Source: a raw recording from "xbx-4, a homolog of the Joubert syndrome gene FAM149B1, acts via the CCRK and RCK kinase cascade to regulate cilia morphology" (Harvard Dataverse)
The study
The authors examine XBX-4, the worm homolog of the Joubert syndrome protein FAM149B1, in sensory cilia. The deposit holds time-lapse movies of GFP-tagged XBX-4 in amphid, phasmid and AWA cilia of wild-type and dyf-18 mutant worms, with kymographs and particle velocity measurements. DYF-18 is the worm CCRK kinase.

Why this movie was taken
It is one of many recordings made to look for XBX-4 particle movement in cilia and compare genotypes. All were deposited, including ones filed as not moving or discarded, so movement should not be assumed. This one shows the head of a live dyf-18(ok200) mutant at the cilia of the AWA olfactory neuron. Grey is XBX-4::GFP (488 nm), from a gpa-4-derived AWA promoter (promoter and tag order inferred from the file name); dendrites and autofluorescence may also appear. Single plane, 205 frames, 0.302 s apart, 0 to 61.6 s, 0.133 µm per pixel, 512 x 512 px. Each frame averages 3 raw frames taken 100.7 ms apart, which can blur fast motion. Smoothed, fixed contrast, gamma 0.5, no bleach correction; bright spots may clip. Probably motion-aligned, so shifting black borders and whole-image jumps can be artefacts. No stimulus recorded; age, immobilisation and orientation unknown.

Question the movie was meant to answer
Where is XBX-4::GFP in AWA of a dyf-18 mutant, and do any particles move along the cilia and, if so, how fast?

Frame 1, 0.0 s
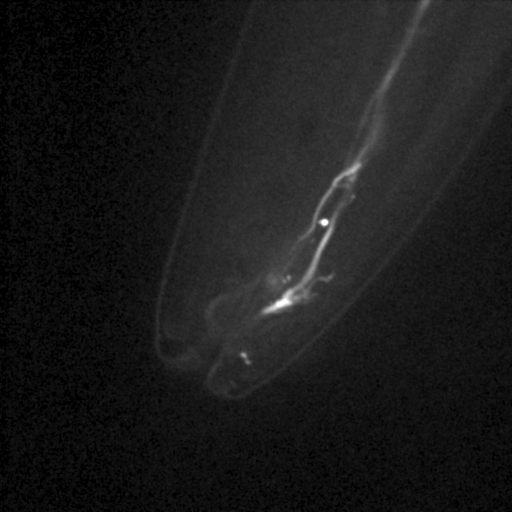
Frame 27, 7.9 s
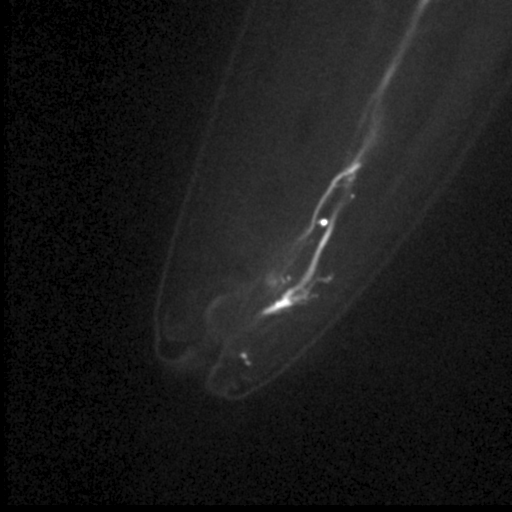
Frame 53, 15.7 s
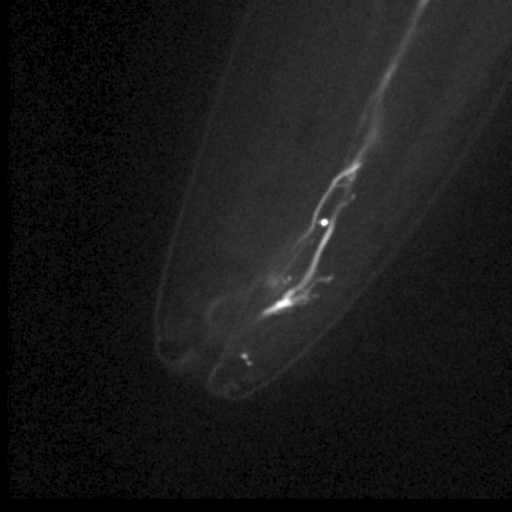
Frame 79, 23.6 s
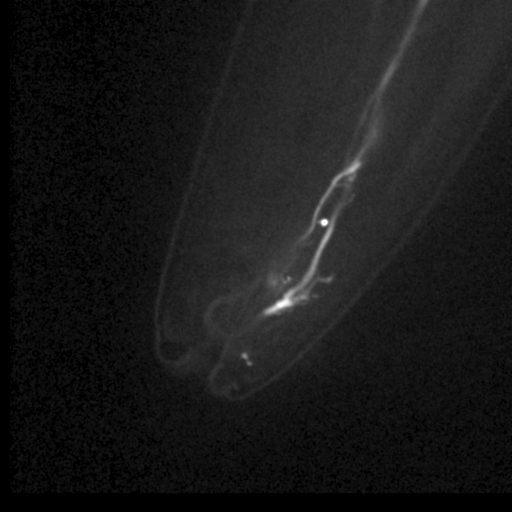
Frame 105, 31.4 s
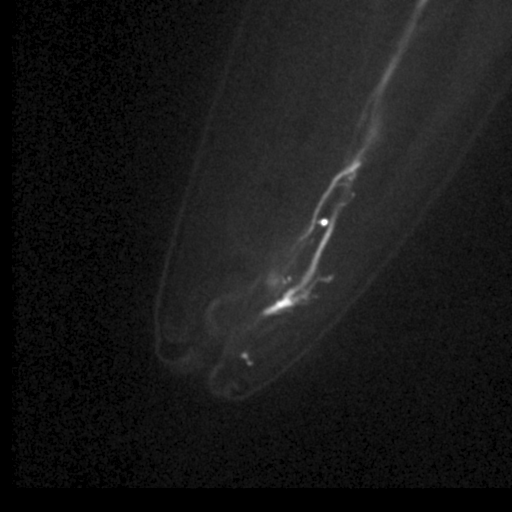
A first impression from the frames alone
The thinner process is brightest at its rear end and drops abruptly, like a tip lying against the dendrite. The thinner process brightens toward the fork, where its strong signal stops sharply; the tract beyond is dimmer and looks like two strands. A dendrite splitting in two would be expected to be at least as bright upstream of the split. An end that is enriched, receives every tracked particle and then stops looks more like a ciliary tip ending beside the dendrite. This supports a cilium turned back from the nose and would make the traffic anterograde.

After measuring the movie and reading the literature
A mutant cilium may point backward
In one worm lacking the kinase DYF-18, a thin sensory process is brightest at its rear end, about 35 µm behind the nose, and its particles run toward that end; because two of three sibling mutants show a cilium turned back from the nose with the same rearward traffic, the bright end is probably, but not provenly, the tip of a backward-grown cilium.

The question is which end of the thin process is the tip. The tests that would settle it, a transition-zone marker and a z-stack, do not exist for this movie, and the turn itself is unseen: no ridge links the front of the process to the bright mass near the nose. The conclusion is therefore an inference about one worm.

The description holds in 205 of 205 frames. The thin process rises from about 0.12 to 0.32 above background, then falls to about 0.05. The fall takes 0.9 µm, nothing is clipped, and integrated signal drops about fourfold, so defocus alone does not explain it. Frame averaging and smoothing would soften such a step, not make one. Particles run rearward at 1.55-1.75 µm/s and slow near 13-15 µm. None was detected in the right rear tract, where an injected train at 30% amplitude was recovered; fainter trains are not excluded. One probable noseward track exists, and tracks fade 2-3 µm before the end, so arrival there is not shown. The merged dendrite further back is as bright as mid-process, which weakens the reader's brightness argument.

Sibling movies favour a turned-back cilium. In 2 of 3 other dyf-18 worms (028, 007) a process turns back from the nose and particles travel from the thick body toward the rear-facing end; 0 of 2 wild types show this shape. The thick body lies 11-15 µm from the nose in 5 of 5 other movies; here the front mass lies at 14-15 µm and the rear end at 35 µm, too far back for a normal base (hand-placed points).

Some measurements go the other way. The speed exceeds sibling anterograde values (0.55-1.4) and published ones (about 1.2-1.3), and it falls toward the end where the siblings' rises. A bright rear end repeats in only 1 of 2 turned-back siblings, and that blob is clipped and dim at first. A ciliary base with retrograde traffic thus stays alive at about 17%, although published retrograde averages (1.1-1.35) do not fit either and anterograde trains would have to be almost invisible. I put the turned-back cilium at about 70%.

Why the cilium would turn, or XBX-4 collect at its end, is untested. Altered AWA cilia in dyf-18 are known (PMC9391949), and the deposit was made to measure this traffic. The source paper and its 2019 predecessor could not be opened, so novelty is unproven. The practical point is modest: in these mutants, rearward motion need not be retrograde.

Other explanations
(1) The rear bright end is a ciliary base and the traffic is retrograde IFT. About 17%. For: bases are bright, a dimmer tract joins behind, particles are faster than sibling anterograde ones and slow toward the end; the few noseward tracks visible in 007 are fast (by eye). Against: 34.9 µm from the nose while bases in 5 of 5 other movies sit at 11-15 µm; anterograde trains, dominant in 2 of 2 turned-back siblings, would have to be almost invisible; published retrograde averages are 1.1-1.35 µm/s.
(2) A dendritic or periciliary (PCMC) branch with dynein-like transport. About 8%. For: ectopic PCMC branches exist in IFT mutants, and a 2022 AWA caption covering dyf-18 marks dendritic branches. Against: repeated one-way traffic like that in sibling cilia, and a bright end. Not tested with a marker.
(3) Strands overlapping in depth or coming into focus. About 4% as the whole cause. For: a side strand joins near 14 µm, at the first brightness step. Against: tract 0.05 plus process 0.11 does not reach 0.32; integrated area falls about fourfold.
(4) Processing artefact. Below 1%. Unclipped and present in 205 of 205 frames. Averaging 3 raw frames blurs a 1.75 µm/s particle by about 0.5 µm and the 0.8 px smoothing softens the edge; neither creates a brightness step or one-way tracks.

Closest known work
Nearest opened: PMC9391949 (passages read). Same lab, gpa-4pΔ6 promoter and dyf-18(ok200); dyf-18 loss elongates cilia and DYF-18 shapes AWA cilia. Differs: static membrane marker; no backward tip or traffic in the passages read. What is left as possibly new: a rear-facing AWA limb with one-way XBX-4 traffic (2 of 3 siblings, plus this worm by inference).
Others:
- Maurya et al. 2019, PMC6482063 (not open; title known from PMC11593760): CCRK/MAK kinases, cilia branching and length. Probably the nearest morphology precedent; unchecked.
- PMC8692433 (source; not open).
- PMC11593760 (passages read): PCMC branches in IFT mutants; basis of rival 2.
- PMC3112216 (passages read): IFT velocities used as reference.
- PMC3555793 (read): MAK, MRK and MOK collect at distal tips in mammalian cell lines; different proteins.
- PMC8500422 (search abstract only, not opened): IFT proteins over-accumulate at tips in ICK mutants; different cell and protein.

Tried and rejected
- First injection test printed empty results because of a key mismatch; repeated in a check.
- Cross-correlation of arrivals with end brightness: only a zero-lag, common-mode peak (0.42); no evidence that arrivals brighten the end.
- Particle counting by stacking: 13 peaks rearward against 7 in the opposite direction; too noisy for a frequency.
- Speed fits inside the bright end (16-18 µm) are unreliable.
- Wild-type kymographs: ratios 0.25-2.04, mostly near 1; they control for shape, not for traffic direction.
- Movie 036: no consistent direction (index -0.18 to 0.13).
- Ridge from thin process to front bright mass: sought, not found.
- The reader's 'a dendrite should be as bright upstream' argument: weakened, since the merged dendrite is as bright as mid-process.

